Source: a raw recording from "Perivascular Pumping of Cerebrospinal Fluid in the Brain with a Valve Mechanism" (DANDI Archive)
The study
The authors image penetrating branches of the middle cerebral artery in living mice, at 0 and 100 µm depth, while air puffs to the whiskers are used to study functional hyperemia (the blood-flow response to neural activity). They ask how arterial wall motion could pump cerebrospinal fluid along the spaces around these vessels.

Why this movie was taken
It is one of many recordings across several mice, not picked for its content, so it may be uneventful. Female C57BL/6JRj mouse 313, 87 days old, recording 3, upper plane (0 µm). One grayscale panel: FITC dye in the blood makes vessel lumens bright, so their width reports diameter; tissue and the fluid space around the vessel are not labelled. The round profile near the centre is the penetrating artery in cross-section; other vessels lie around it. Timing: baseline 0-30 s, air puffs 30-60 s (protocol timing), no stimulus 60-89 s. Each of the 178 frames averages 57 raw frames (about 0.5 s), so heartbeat pulsation is not resolved. Contrast is fixed; motion and bleaching are uncorrected. Comb-like edges would be a scan artefact. Scale is not recorded; the picture may be rotated or mirrored.

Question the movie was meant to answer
Does the artery's lumen diameter change around whisker stimulation and, if so, how and when?

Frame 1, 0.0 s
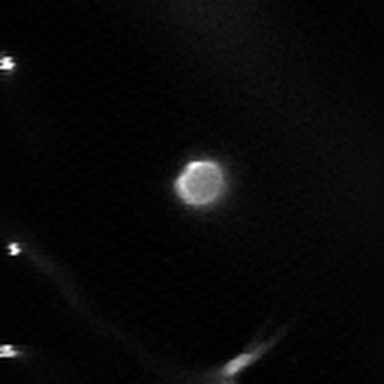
A penetrating branch of the middle cerebral artery carries blood from the brain surface down into the cortex, and its tone sets how much reaches the capillaries below. Smooth muscle encircling the endothelium holds the vessel partly constricted. In other work, active neurons, interneurons and astrocytes release signals that relax this muscle, and endothelial cells help spread the relaxation upstream, so arteries typically widen within a second or two of whisker stimulation. The experiment tests for that response. Because fluid runs in a space outside the wall, any widening could displace it, but muscle, wall and fluid are all unlabelled here and only the lumen can be read.

At the start of baseline, before any puff, the artery is open and perfused: FITC-plasma fills a nearly round lumen with a sharp margin. The core is dimmer than the rim, probably because red cells, which exclude the dye, crowd the centre and leave a plasma-rich layer along the wall. The rim is brightest on one side, where the outline is slightly notched; an oblique course or a nearby bend could explain this. Smaller vessels at the field's edges also carry dye. One frame cannot reveal tone, so this diameter serves as the resting reference.

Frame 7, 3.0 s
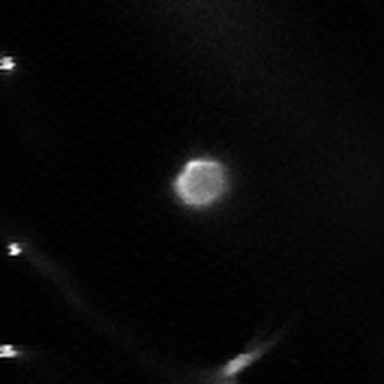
The artery is dilating slightly during rest, well before any puff, so its smooth muscle is probably relaxing spontaneously. The lumen grows gradually over these three seconds, by about 4% in diameter. The brightly rimmed side and the shoulder next to it move outward most, while the notched side and the side facing the bright rim advance less. The neighbouring vessels hold their positions, which argues against sideways tissue motion, but a small focus shift along an oblique vessel could also contribute, particularly since the bright margin has softened and its rim has faded a little.

In other work, cortical arteries show slow vasomotion at around 0.1 Hz, and brief whisking, fidgeting or arousal can dilate them without an experimenter's stimulus (PMC8802326). Either could be acting here; neither behaviour nor neural activity is shown. The uneven expansion may mean the wall is freer to move on one side, though the wall itself is unlabelled. The first frame is therefore not a stable resting reference: any puff response must be judged against this baseline fluctuation.

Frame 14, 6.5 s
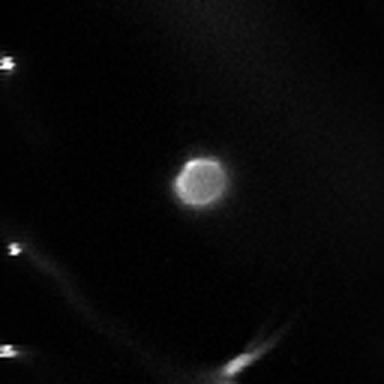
The artery is still widening at rest, so its smooth muscle is probably continuing to give up tone with no puff to drive it. The lumen gains almost another 4% in diameter over these 3.5 s, gradually and at about the same pace as before. All margins move outward this time: the side opposite the notch and the side with the brightest rim gain most, and the notched side and the side facing the bright rim gain less. Growth on every side while neighbouring vessels stay in place fits a loss of circumferential tone better than sideways motion.

The plasma-rich rim is brighter and crisper again while the lumen has become larger. This weakens, without excluding, the idea that a focus shift produced the enlargement, since blur alone should have reversed as the margin sharpened. In all, the artery has widened by about 7-8% since the recording began. A slow vasomotion cycle near 0.1 Hz would be expected to constrict again within the next several seconds, whereas a sustained calibre would point more toward a change in arousal, settling after the start of the recording, or a drift in plane.

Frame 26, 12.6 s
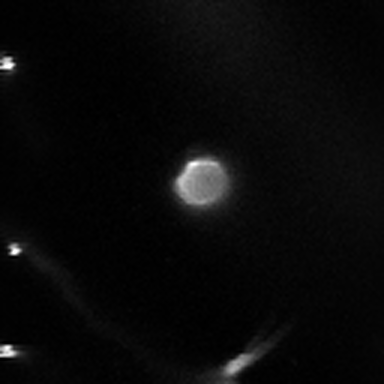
The artery has largely held its enlarged calibre for another six seconds, so smooth muscle tone is probably near a plateau. The lumen reaches its largest resting calibre at about 7.5 s, slips back by only 1-2% over the next couple of seconds, and then stays level. The full return expected from a regular vasomotion cycle near 0.1 Hz has not appeared, which makes a slower fluctuation, a lasting arousal-related shift or a small plane drift more plausible. Behaviour is not shown, so these cannot be separated.

The cross-section has shifted slightly instead: the notched margin lies a little farther in and the side opposite a little farther out, with almost no net change in width between them. Neighbouring vessels stay in place, so little tissue motion is involved across the field. The artery may be moving or bending locally, or a slight depth shift may be sampling another part of an oblique lumen. The baseline remains unstimulated.

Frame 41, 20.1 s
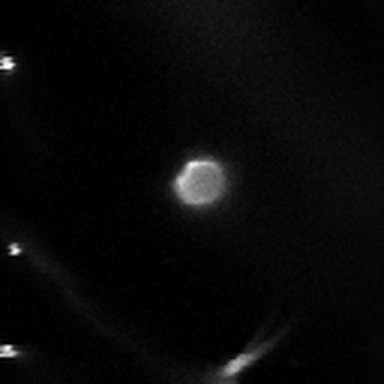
The artery is narrowing again while still at rest, so its smooth muscle has probably regained some tone. The lumen loses about 2% in diameter, gradually: it holds until about 14-15 s, then drifts down until about 19 s and levels off. Width falls by roughly 3% between the notched side and the side opposite, and by about 2% across the other axis. The side opposite the notch draws in most, the same side that had moved farthest out by 12.6 s, while the notched margin moves slightly outward.

This partial reversal makes a lasting arousal shift or one-way plane drift less likely than it seemed at 12.6 s. A slow, irregular vasomotion swing or recovery from a brief spontaneous arousal fits better, though one swing cannot establish a rhythm. Neighbouring vessels remain in place, which argues against sideways motion of the field, but a reversible depth shift through an oblique lumen could still mimic part of it. Resting calibre therefore varies by several percent before any puff, although the recent changes are gentle.

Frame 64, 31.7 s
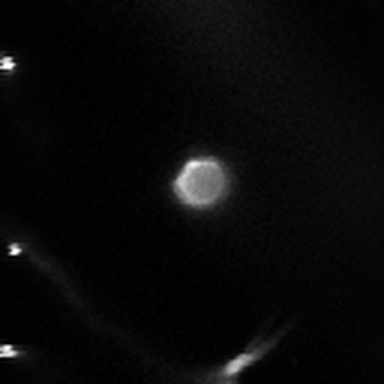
The artery is widening slightly again, and most of the change comes before the puffs are due at 30 s, so it probably reflects another small spontaneous loss of smooth muscle tone rather than functional hyperemia. The lumen gains about 2% in diameter: it is flat until about 26.5 s, rises by about 1-2% up to 27.7 s, and then stays nearly level. Between 29.7 and 31.7 s, which spans the scheduled puff onset, I see no distinct step. In other work dilation can begin within a second or two, so this may simply be too early to judge.

Most margins advance a little while the notched margin stays put, and the notch straightens into a nearly flat edge. That fits circumferential relaxation, although sampling an oblique lumen at a slightly different depth could also reshape the outline. Neighbouring vessels stay in place. A second small upswing is compatible with slow, irregular vasomotion. The artery enters stimulation close to its average resting calibre, so little of any evoked response should be hidden or inflated by this rise.

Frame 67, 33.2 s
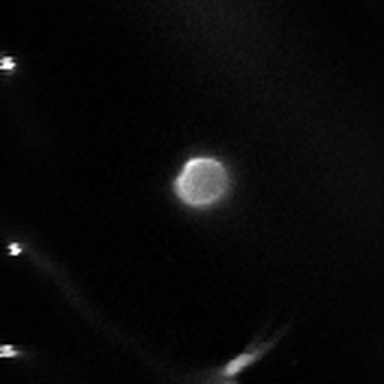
The artery is dilating, now with timing that fits functional hyperemia: about 2-3 s after the puffs were due, its smooth muscle is probably relaxing as signals from whisker-driven neurons and endothelium arrive. The lumen gains about 3.6% in diameter within 1.5 s, and it accelerates: the rise is slight at first and steepest in the last half second, up to 33.2 s. The margin advances mainly opposite the notch and along the brightly rimmed side, while the notched side stays nearly fixed.

The rim is crisper while the lumen is larger, so defocus blur does not explain the gain, though a depth shift through an oblique lumen still could contribute. Neighbouring vessels stay in place. The gain itself is similar to the early resting swing but came in half the time, and it has carried the artery about 2% beyond its widest resting calibre. That favours an evoked response, although timing in one trial does not prove it. Further growth, or a calibre held through the puffs, would strengthen that reading.

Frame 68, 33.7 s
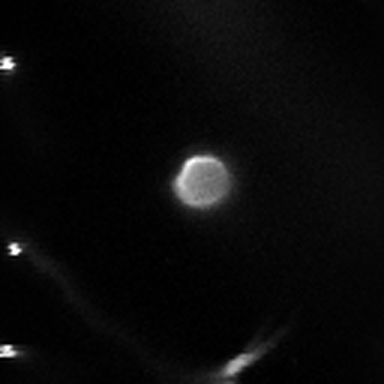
The artery is still dilating and has now added about 4% in diameter within a single half-second step, so its smooth muscle is probably relaxing quickly as part of a whisker-evoked response. The lumen margin moves outward on every side: most along the brightest rim, less opposite the notch, and even the notched margin advances by about half as much as the bright side. This all-round growth fits relaxation of muscle around the circumference better than a sideways shift would, and neighbouring vessels hold their positions.

Coming on top of the rise up to 33.2 s, this step is about twice as large as any half-second change seen at rest, and the artery is now about 6% wider than at any time in the baseline. Both strengthen the case for functional hyperemia. The bright rim stays distinct, so blur does not explain the gain, although a small depth change along an oblique vessel could still alter it. If the calibre is real, the wall would be pushing into the surrounding fluid space, but that space is unlabelled.

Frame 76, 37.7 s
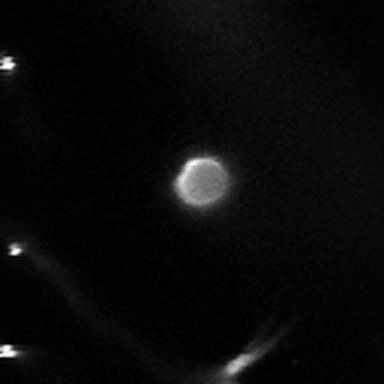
The artery reached an early peak and is now narrowing again, although the puffs should continue until 60 s, so its smooth muscle has probably regained some tone after the first relaxation. The lumen goes on widening for about a second after 33.7 s, to about 12% above its calibre just before the puffs at 34.7-35.2 s, and then loses about 6% by 37.7 s. The steepest loss is between 35.7 and 36.2 s. The margins draw in on all sides, most along the brightest rim, and the notched side takes part too.

Neighbouring vessels stay in place, so sideways motion is unlikely, but a small depth shift could still contribute. The peak lies well outside the resting range and came about five seconds after the scheduled puff onset. In awake mice, arterioles likewise reached an early peak within the first 5 s of whisker puffs (PMC9780254). That fits an evoked response followed by adapting neural drive better than another resting swing. The artery remains slightly wider than at any time before the puffs, and whether it plateaus there should help decide.

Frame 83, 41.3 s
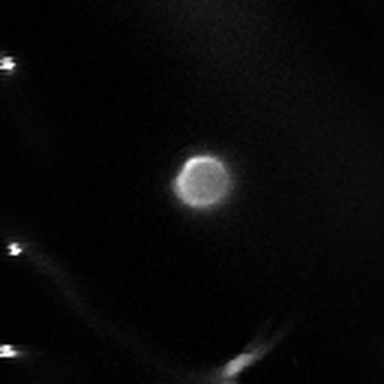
The artery is dilating again while the puffs should be continuing, so its smooth muscle has probably relaxed a second time. After 37.7 s the lumen first narrows by another 2%, to a low at 39.7 s that is still about 3% above its calibre just before the puffs. It then widens by about 6%, starting slowly from about 40 s and most steeply between 40.7 and 41.3 s. The largest advances are along the side with the brightest rim and opposite the notch, with a smaller gain on the side facing the bright rim and least on the notched side.

The lower calibre was therefore a pause rather than a lasting plateau. Renewed whisker-driven signalling or a bout of arousal could explain the rebound, but so could vasomotion: this rise follows the one at 32-34 s by about 8 s, close to a 0.1 Hz cycle. In awake mice, long puff trains can also produce a second, later phase of dilation that depends on astrocytes (PMC9780254). Neighbouring vessels stay in place and the rim remains distinct, so a depth shift alone is unlikely. Whether the dilation persists will matter.

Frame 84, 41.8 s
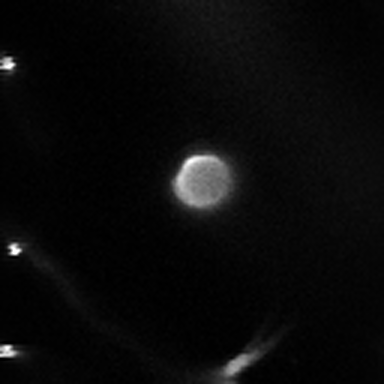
The artery is still dilating, so the second relaxation of its smooth muscle has carried on beyond the step at 41.3 s. The lumen gains almost another 4% in diameter in half a second, and at about 13% above its calibre just before the puffs it is now slightly wider than at the early peak. Its margin moves outward around the whole circumference, most clearly on the shoulder between the brightest rim and the side opposite the notch, which fills out and makes the profile rounder. The notched side, which has moved least so far, also edges outward by about a pixel.

Growth in all directions while neighbouring vessels hold still fits loss of circumferential tone better than sideways motion. Two successive large steps in the same direction also make a single-frame jitter unlikely. The bright rim is at least as crisp as before, so blur does not account for the gain. Renewed whisker-driven signalling, arousal or vasomotion could each be relaxing the muscle. How long this calibre lasts while the puffs should continue remains the useful test.

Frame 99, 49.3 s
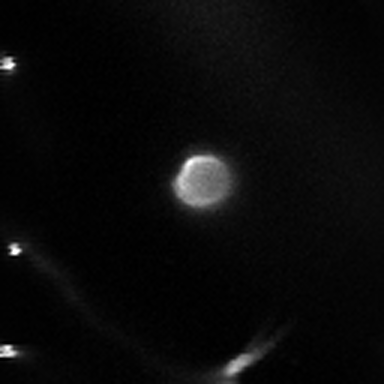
The artery reaches its widest calibre and then stays enlarged through the middle of the puff period, so its smooth muscle has probably remained relaxed since the second dilation. The lumen peaks at 42.3-42.8 s, about 16% wider than just before the puffs. It then narrows by about 4% up to 45.3 s, widens again by 2-3% at about 47-48 s, and is narrowing once more by 49.3 s, when it is still about 10% above its pre-puff calibre. Unlike the early peak, which was mostly lost within a few seconds, this enlargement has lasted about 7.5 s.

That persistence fits continuing vasodilator drive from whisker-activated neurons and endothelium, with tone wavering on top of it at intervals of about five seconds. Calibre has stayed far outside the resting range throughout, so a resting swing alone is a poor explanation, but sustained arousal could do the same. The notch has deepened again, so the rounding at 41.8 s was partly a temporary shape or depth change. Neighbouring vessels stay in place. Constriction after the puffs are due to stop at 60 s would strengthen the evoked reading.

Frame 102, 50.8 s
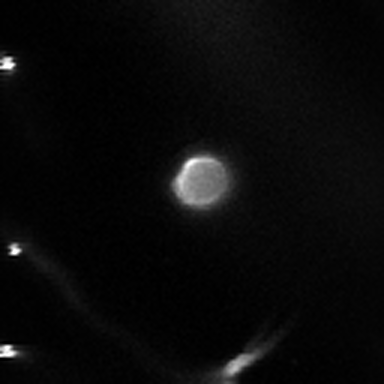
The artery is narrowing while the puffs should still be running, so its smooth muscle is probably regaining tone after the second enlarged phase. The lumen loses about 2.5% in diameter in 1.5 s, continuing a decline that was already under way at 48.8-49.3 s, and brings the total loss since 48.3 s to about 5%. The side opposite the notch and the shoulder next to it draw in most, the brightly rimmed side less, and the notched side and the side facing the bright rim hardly at all.

The retreat is one-sided, but neighbouring vessels hold still and the diameter itself falls, which fits constriction better than sideways motion; a small depth shift could still contribute. Because this precedes the scheduled puff end by about 9 s, the loss of stimulation cannot explain it. Fading neural drive, falling arousal or slow vasomotion could, so the evoked enlargement is not a steady plateau. The artery nevertheless remains about 8% wider than just before the puffs, outside its resting range.

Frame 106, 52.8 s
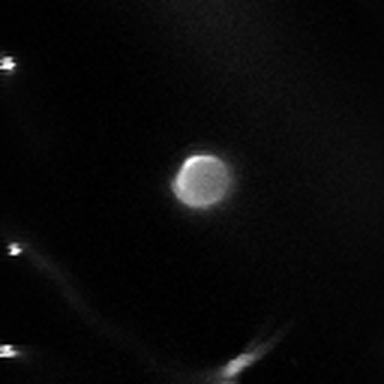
The artery is dilating again while the puffs should still be running, so its smooth muscle has probably given up the tone it regained at 50.8 s. Lumen diameter changes little for a second, then rises by almost 3% in one half-second step up to 52.3 s and keeps that calibre at 52.8 s, for a total gain of about 3%. The shoulder beside the bright rim and the side opposite the notch advance most, and the remaining margins, including the notched one, move outward slightly. The indentation flattens and the bulge beside it stands out less.

The narrowing at 50.8 s was therefore a brief dip, not the end of the enlarged phase; the artery is again about 11% wider than just before the puffs. Continued whisker-driven vasodilator signalling with tone fluctuations fits this, but so does arousal, and vasomotion may ride on top of either. Neighbouring vessels stay in place, which argues against sideways motion. Faint scan striping along the brightest margin makes its exact position less certain.

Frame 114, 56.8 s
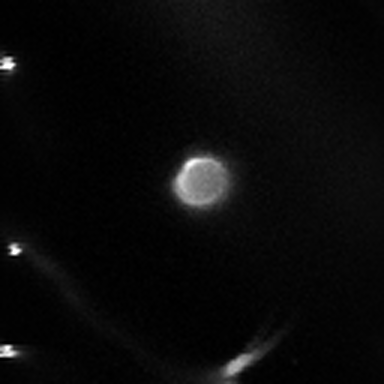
The artery is narrowing again about 3 s before the puffs are due to stop, so its smooth muscle has probably regained tone while stimulation should still be running. The lumen holds its enlarged calibre until about 54 s, then declines by nearly 4% up to 56.8 s: about half is lost by 55.3 s and most of the rest in the last half second. It loses more between the brightly rimmed side and the side facing it than across the other axis. The notched margin retreats least.

The artery therefore appears to fluctuate within the puff period rather than hold one steady plateau. Fading or adapting neural drive, falling arousal or irregular vasomotion could each restore tone, but the end of the puffs cannot be the trigger. Neighbouring vessels stay in place, arguing against sideways motion. The plasma-rich rim now stands out around more of the lumen, so a small depth shift may contribute. The artery is still about 7% wider than just before the puffs, but any further constriction after 60 s must be judged against this earlier start.

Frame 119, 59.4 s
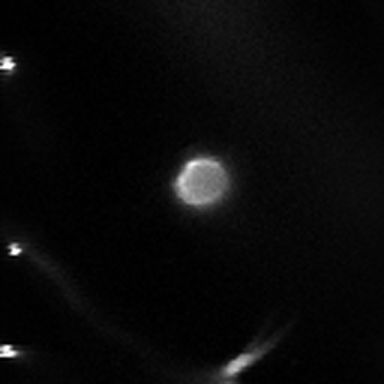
The artery is still constricting before the puffs are due to stop, so its smooth muscle is probably continuing to regain tone. The lumen loses another 4% or so in diameter over these 2.5 s, in small successive steps, and both axes narrow about equally. The brightly rimmed side and the notched side draw in most, with smaller retreats opposite the notch and on the side facing the bright rim. Inward movement on every side while neighbouring vessels stay in place fits circumferential constriction better than sideways motion. The bright rim is also weaker and patchier, so a small depth shift may contribute.

Unlike the brief dip at 50.8 s, this narrowing has not rebounded: it has run for about five seconds and taken away about 8% of the calibre held at 52.8 s. The artery is now only about 3% wider than just before the puffs, back inside its resting range. Most of the enlargement has therefore been lost while stimulation should still be running, which points to adapting neural drive or falling arousal rather than to stimulus withdrawal. Little dilation is left for the end of the puffs to reverse.

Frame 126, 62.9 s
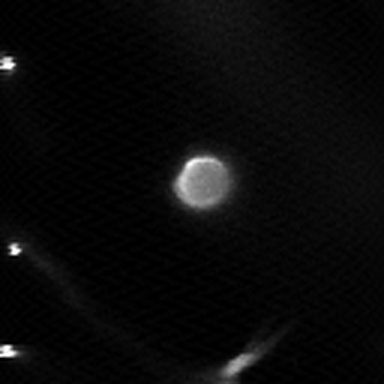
The artery is dilating strongly again, although the puffs were due to stop at 60 s, so its smooth muscle has probably lost tone without continuing whisker drive. The lumen stays near its reduced calibre until about 60.4 s, edges up by 1-2% to 61.9 s, and then gains about 4% in the next second, for a total of about 6%. Apart from the notched margin, which stays nearly fixed, all sides advance by similar amounts, and both axes widen. In size and speed this surge approaches the rises seen during the puffs, and it carries the artery to almost 9% above its pre-puff calibre, beyond the resting range.

This is the opposite of the constriction that stimulus withdrawal would predict. A reaction to the puffs ending, a bout of movement or arousal, or irregular vasomotion could each cause it; in awake mice, small body movements drive dilations of this kind (PMC8802326). Lingering vasodilator signals would more readily slow a constriction than start a new dilation. Neighbouring vessels stay in place, but a depth shift could exaggerate the gain. Later constriction could still reveal a delayed recovery.

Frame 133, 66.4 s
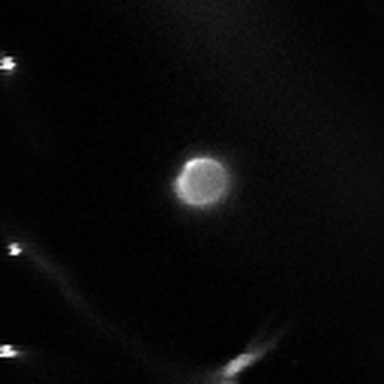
The artery is constricting about 4-6 s after the puffs were due to stop, so its smooth muscle has probably regained most of the tone it lost at 62.9 s. The lumen rises by another 1% to a peak at 63.4-63.9 s, changes little until about 65 s, and then shrinks, ending about 4% below that peak. It narrows by about 5% between the brightly rimmed side and the side facing it, and about 3% across the other axis. The side opposite the notch and the side facing the bright rim draw in most, the bright side less, and the notched margin stays nearly fixed.

Retreat on several sides fits circumferential constriction and could be the delayed recovery expected once whisker-driven dilator signals fade. It mainly reverses the preceding upswing, though, so irregular vasomotion or falling arousal fits as well. The artery is still about 5% wider than just before the puffs. Neighbouring vessels stay in place, but the tapering vessel nearby changes slightly in outline, so a small depth shift may contribute. A lasting low calibre would favour recovery.

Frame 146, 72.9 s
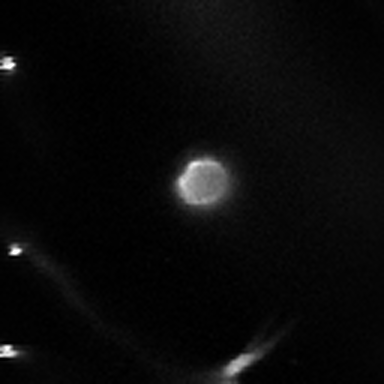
The artery is probably constricting a little further, about 12-13 s after the puffs were due to stop, as its smooth muscle adds to the tone regained by 66.4 s. The lumen roughly keeps that reduced calibre until about 71.9 s, then loses several percent between the brightly rimmed side and the side facing it, mostly in the last second. The bright side retreats most. The other axis narrows less, and this time the notched margin moves inward while the side opposite stays nearly fixed.

The absence of a rebound over 6.5 s favours delayed recovery after fading dilator signals over another quick vasomotion swing, though falling arousal would look the same. The latest step is less secure: the outline turns angular, as at 59.4 s, and the tapering vessel nearby changes slightly, so a small depth shift through an oblique lumen may contribute. Persistence at this calibre would support true constriction.

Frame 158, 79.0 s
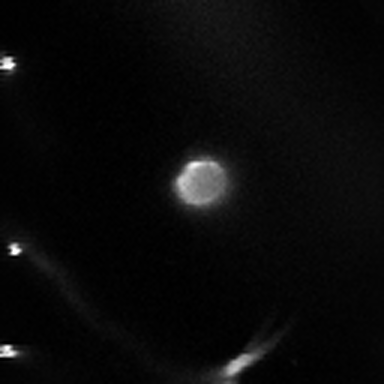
The artery is holding the reduced calibre it reached at 72.9 s, so its smooth muscle has probably kept its regained tone for another six seconds. Lumen width at 79.0 s is nearly the same along both axes, with only small, reversible fluctuations in between, including a slight widening near 77 s that did not last.

That persistence, now about 19 s after the puffs were due to stop, supports real constriction at 72.9 s and makes a brief vasomotion dip less likely. It fits tone recovering after whisker-driven dilator signals fade, but lower arousal or a slow spontaneous fluctuation would look the same.

The notched margin has edged back outward while the side opposite has drawn in slightly. These offset each other, so the inward move of the notched margin at 72.9 s was probably partly a small positional or depth shift. Neighbouring vessels hold their positions, although the tapering vessel's fork looks a little more distinct, consistent with a slight depth change.

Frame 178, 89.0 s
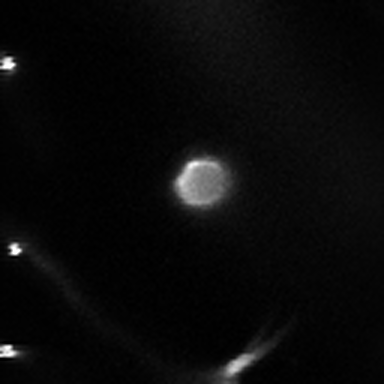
The artery is probably widening slightly again, 24-29 s after the puffs were due to stop, as its smooth muscle gives up a little of its regained tone. The lumen stays at its pre-puff calibre until about 84 s, gains about 3% up to 86 s, and then settles about 2% wider than at 79.0 s. Small gains appear on most sides and none dominates. With no scheduled stimulus, irregular vasomotion or arousal fits best. Neighbouring vessels stay in place, but the tapering vessel has brightened and the side opposite the notch has a softer margin, so a small depth drift may account for part of this.

The recovery after 72.9 s was therefore followed by ordinary resting fluctuation. Across the recording, this artery's lumen does change: it first left its resting range about 2.5-3 s after the scheduled puff onset, peaked about 12% and then 16% above its pre-puff calibre, and lost most of that before 60 s. Settled resting swings were only a few percent, so they do not match these peaks. Functional hyperemia is the best reading, but the fluctuation during the puffs and the surge at 63 s show that arousal or spontaneous tone changes also act, and one trial cannot apportion them.

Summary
The penetrating artery feeds the cortex below, and smooth muscle around it sets its calibre. In other work, whisker-driven neurons, astrocytes and endothelium relax that muscle. Here only the FITC-plasma lumen is visible, so tone is inferred.

At rest the artery widened by 7-8% over the first 7 s, drifted back by about 4% up to 20 s, then varied by only 1-2% until the puffs. It left its resting range at about 33 s, peaked 12% above its 20-30 s calibre at 35 s, and fell to 3% above by 39.7 s. A second dilation reached its widest, 16% above, at 42.3-42.8 s. It stayed 10-14% enlarged until about 49 s, dipped to 8% at 50.8 s, recovered to 11% at 52.8 s, and then constricted steadily to about 3% by 59.4 s, before the puffs were due to stop. A surge after they stopped took it to 10% at 63.4-63.9 s. It then narrowed, back to pre-puff calibre by about 79 s, and ended about 2% wider. Neighbouring vessels moved far less than the artery's wall, so sideways motion explains little of this.

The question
Yes, the lumen changes around stimulation. It first exceeds its resting range 2.5-3 s after the scheduled puff onset, averages about 8-9% wider during the puffs, and peaks at 16%. Its largest half-second steps are about twice any seen at rest. The enlargement comes in two main surges with smaller fluctuations, and most of it is gone before 60 s.

Functional hyperemia is the best explanation. Two other recordings of this mouse, one at each depth, leave their resting range at about 33 s and peak 13-16% up at about 35 s, as does one recording from a second mouse; one from a third mouse shows no clear response. In awake mice, puffs sustained for 30 s also gave an early peak within 5 s and a later phase (PMC9780254). The later surges differ between recordings, and the one at 63 s has no counterpart in this mouse's other two, so it more likely reflects arousal, movement or spontaneous tone. The initial rise also opens those two recordings, so it may be a response to, or settling after, the start of imaging. Without behaviour or a puff marker, arousal evoked by the puffs and a contribution from depth shift cannot be excluded.

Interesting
1. The artery widens unevenly: between quiet baseline and 42-43 s, the notched side and the bulge beside it move only about a quarter to a half as far as the side opposite. Tethering or a neighbouring structure might restrain that side, steering fluid displacement. I am fairly sure of the asymmetry, unsure of the cause. Labelling the wall and perivascular space in z-stacks would test this.

2. A notch and adjoining bulge persist throughout, and the notch's depth varies slightly without following calibre in any consistent way. They could mark a branch origin, a fold or an oblique lumen; the small variations are close to the limit of what the picture resolves. Confidence is low. Fast volumetric imaging with labelled smooth muscle would separate these.

3. The lumen's core stays dimmer than its rim, and the rim is brightest on one side, standing out most when the artery is widest. Red cells may concentrate centrally, leaving an uneven plasma layer that could affect how they divide at branches. The pattern is clear, but its meaning is only moderately likely because optics and oblique geometry could contribute. Labelled red cells with line scans across the lumen would test it.

